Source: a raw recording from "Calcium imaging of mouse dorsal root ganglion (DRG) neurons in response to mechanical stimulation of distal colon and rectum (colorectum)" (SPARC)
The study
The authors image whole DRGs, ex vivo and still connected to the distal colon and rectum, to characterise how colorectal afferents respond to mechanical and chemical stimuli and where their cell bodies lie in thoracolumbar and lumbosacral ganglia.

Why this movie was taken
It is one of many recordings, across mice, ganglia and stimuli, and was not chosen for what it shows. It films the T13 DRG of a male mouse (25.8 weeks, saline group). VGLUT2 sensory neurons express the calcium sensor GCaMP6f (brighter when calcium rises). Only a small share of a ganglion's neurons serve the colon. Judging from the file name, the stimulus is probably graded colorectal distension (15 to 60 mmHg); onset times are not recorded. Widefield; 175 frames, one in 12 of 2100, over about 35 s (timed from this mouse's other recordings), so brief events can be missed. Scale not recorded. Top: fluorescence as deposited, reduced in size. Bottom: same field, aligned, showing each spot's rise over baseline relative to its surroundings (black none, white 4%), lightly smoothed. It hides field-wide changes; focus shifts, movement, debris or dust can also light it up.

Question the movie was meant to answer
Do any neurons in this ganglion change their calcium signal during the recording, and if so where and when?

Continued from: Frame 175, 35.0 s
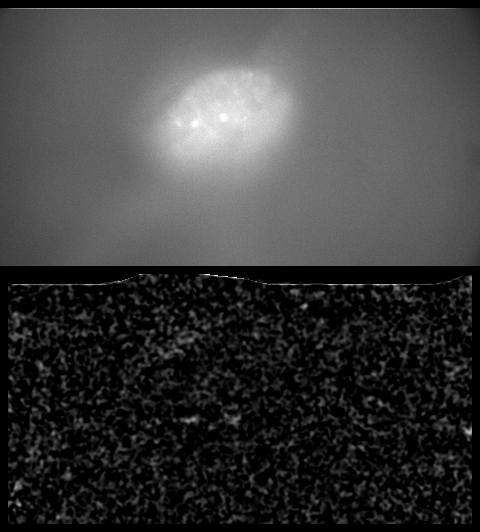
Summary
Stretch of the colon opens mechanically gated channels in sensory endings. Spikes reaching a DRG soma admit calcium, so GCaMP6f in VGLUT2 neurons should brighten quickly and dim more slowly. Here no soma did so convincingly. Three prominent somata stayed visible throughout, with only small changes in contrast. The two brightest reach the top of the display range in this copy, so their small apparent gains while the haze around them dims are not evidence of calcium.

The clear events were four displacements of the ganglion, seen in the deposited recording's blank border and in dust shadows fixed on the optics. Outward slides came near 5.0, 11.3, 17.7 and 24.3 s, and returns near 9.5, 16.1, 22.7 and 29.4 s. Each hold lasted about 5 s, with rests of about 1.5 s, and each carried the tissue farther, from nearly one soma diameter to almost two. The tissue then stayed still, partly returned, from about 29.6 s. A comparable preparation used 5 s steps of 15, 30, 45 and 60 mmHg [PMC6513768], so the slides probably mark the distension steps. A second recording of this ganglion repeats them at the same moments; a shear-flow recording instead shows one displacement of about 22 s. Another mouse's distension recording shows jumps of similar timing.

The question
No neuron shows a convincing calcium change, so there is no response to place, although the likely stimulus times are now known. Spots in the lower ganglion swap sides of dark patches as the tissue moves, and cell-free spots change with them. A level band is a fixed seam of the sensor. Raw brightness of the ganglion falls slightly at the outward slides rather than rising, so no shared activation is hidden by the map. In added test signals, a brief local rise of 3% was always found and 2% usually, but 1.5% mostly missed. The second recording, probably at another depth, does hold one soma about 3% above its later level, fading by about 8 s without following the steps; such a signal would have been seen here. Weak, brief or out-of-focus responses could still have been missed, so silence cannot show that T13 is insensitive to distension.

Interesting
1. Distension probably tugs the ganglion farther at each higher pressure, and the tissue does not fully return between steps. Confidence is high for the movement and for its link to the recording's timing, moderate for the pressure of each step. Record pressure with the images, and clamp the nerve near the ganglion to see whether the movement stops.

2. Four probable pressure steps, the last likely noxious, evoke no detectable response in this plane. Colon-supplying neurons are few, and may lie deeper, or the nerve may conduct poorly. Confidence is high for the absence of a clear local rise, low for why. Image more depths at full speed, with nerve stimulation as a positive control and retrograde labelling of colonic neurons.

3. Three somata stay brighter than their neighbours. They may express more GCaMP6f, hold higher resting calcium, be injured, or lie nearer focus. Confidence is high that they are persistently bright, low for why. Take a focus series, then calibrate with ionomycin and calcium-free solution, and add a viability dye.

